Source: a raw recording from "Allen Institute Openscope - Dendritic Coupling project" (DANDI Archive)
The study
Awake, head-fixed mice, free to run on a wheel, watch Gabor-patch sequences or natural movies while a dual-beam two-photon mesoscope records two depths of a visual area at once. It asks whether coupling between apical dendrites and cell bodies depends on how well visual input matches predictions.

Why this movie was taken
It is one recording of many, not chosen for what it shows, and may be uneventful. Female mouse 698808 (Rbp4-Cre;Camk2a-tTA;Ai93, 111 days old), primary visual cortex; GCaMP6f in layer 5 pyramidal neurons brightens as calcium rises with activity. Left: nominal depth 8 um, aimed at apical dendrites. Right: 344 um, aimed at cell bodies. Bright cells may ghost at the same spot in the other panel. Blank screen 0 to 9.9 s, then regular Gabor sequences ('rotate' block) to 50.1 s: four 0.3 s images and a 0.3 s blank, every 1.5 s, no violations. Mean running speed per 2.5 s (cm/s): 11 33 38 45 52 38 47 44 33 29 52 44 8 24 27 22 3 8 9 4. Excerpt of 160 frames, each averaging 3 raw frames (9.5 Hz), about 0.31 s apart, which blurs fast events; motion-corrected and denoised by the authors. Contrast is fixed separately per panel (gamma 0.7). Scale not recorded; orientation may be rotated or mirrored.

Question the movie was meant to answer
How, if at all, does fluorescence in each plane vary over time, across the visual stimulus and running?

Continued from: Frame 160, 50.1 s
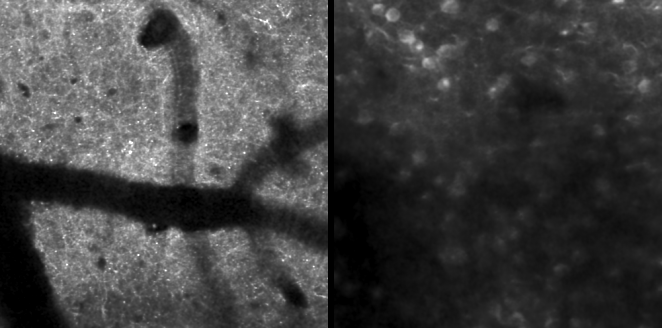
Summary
Layer 5 pyramidal neurons receive input on basal dendrites and on a layer 1 tuft, and spikes or dendritic calcium events can load either end with calcium. Here individual cells and branches were active sparsely and briefly, over a diffuse background that itself rose and fell by a few percent, usually in both planes together. Under the blank screen, somata fired in turn, tuft branches flared together at 1.6 and 2.8 s, and several somata were very bright at 5.4 to 6.6 s. Soon after Gabors began, a tuft flare starting at 12.3 to 12.6 s overlapped the strongest somatic burst, at 12.9 to 13.2 s. Tufts were dark by 13.9 s, while that soma decayed with a half-time of about 0.9 s and was near its earlier level by 17.6 s. Activity then stayed scattered, with tuft events at 29.3, 30.6, 35.0, 40.0, 43.2 and 50.1 s. Some accompanied bright somata, as at 35.3 s; others did not, as at 50.1 s. Strong somatic firing also occurred without a broad flare, as at 5.4 s.

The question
The movie answers this partly. Fluorescence clearly varies in both planes: somatic signals often last seconds, whereas multi-branch tuft events usually last about a second or less. Neither plane shows a sustained change when Gabors begin at 9.9 s, and individual branches show no reliable locking to sequences; any locking among somata is weak. The diffuse signal does follow the stimulus later: from about 30 s it rises in both planes after most sequence onsets (11 or 12 of 13), peaking roughly 0.3 to 0.5 s after onset, with a mean swing of about 1.5% of the displayed signal in layer 1 and 3% in the deep plane. No such rise is detectable from 9.9 to 30 s. The later period has slower running, but time in the block changed too, so the cause cannot be separated. Running otherwise shows no simple relation: tuft events occurred at averages of 33 to 52 cm/s (2.8, 12.6 s) and 3 to 8 cm/s (30.6, 40.3, 43.2 s). The deep background drifts down slightly by the end, which bleaching or falling activity could explain. Speed bins are coarse and this is one excerpt, so modest effects remain possible.

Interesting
1. Compartment order varied, and bursts did not re-light the same branches. Tufts led the brightest soma at 12.3 to 12.9 s, but a bright soma led at 34.7 to 35.0 s. The brightest soma also burst at 1.6 s, and the soma active at 43.2 s fired more strongly at 2.8 s, without lighting the branches seen later. Either these somata do not own those branches, or some bursts fail to reach the tuft, as around 40% of somatic events did in other work [PMC6974354]. Confidence is moderate that branches differ, low for the cause. Sparse labelling, tracing and faster simultaneous imaging would test it.

2. A few elements fired together more than once. The bent process and one shaded soma flared together at 34.0 and 35.6 s, but at 10.1 to 10.4 s the process fired without that soma. One better-lit soma and a branch at the vessel's bend lit together at 37.2 and 40.0 s, but not at 49.2 s. These could be shared input or parts of one neuron. Confidence is low. Correlations across the full session against shuffled data, plus tracing, would test it.

3. Some thin branches lit alone or for longer than most. The branch at the bend lit twice between 6.6 and 8.5 s in step with a short deep process. Local dendritic spikes are possible, but branch-specific events are rare in V1 layer 5 tufts, about 3% in other work [PMC6974354], so an unseen or partly seen cell is more likely. Confidence is low to moderate. Volumetric imaging of one traced neuron, with NMDA-receptor block, would separate these.

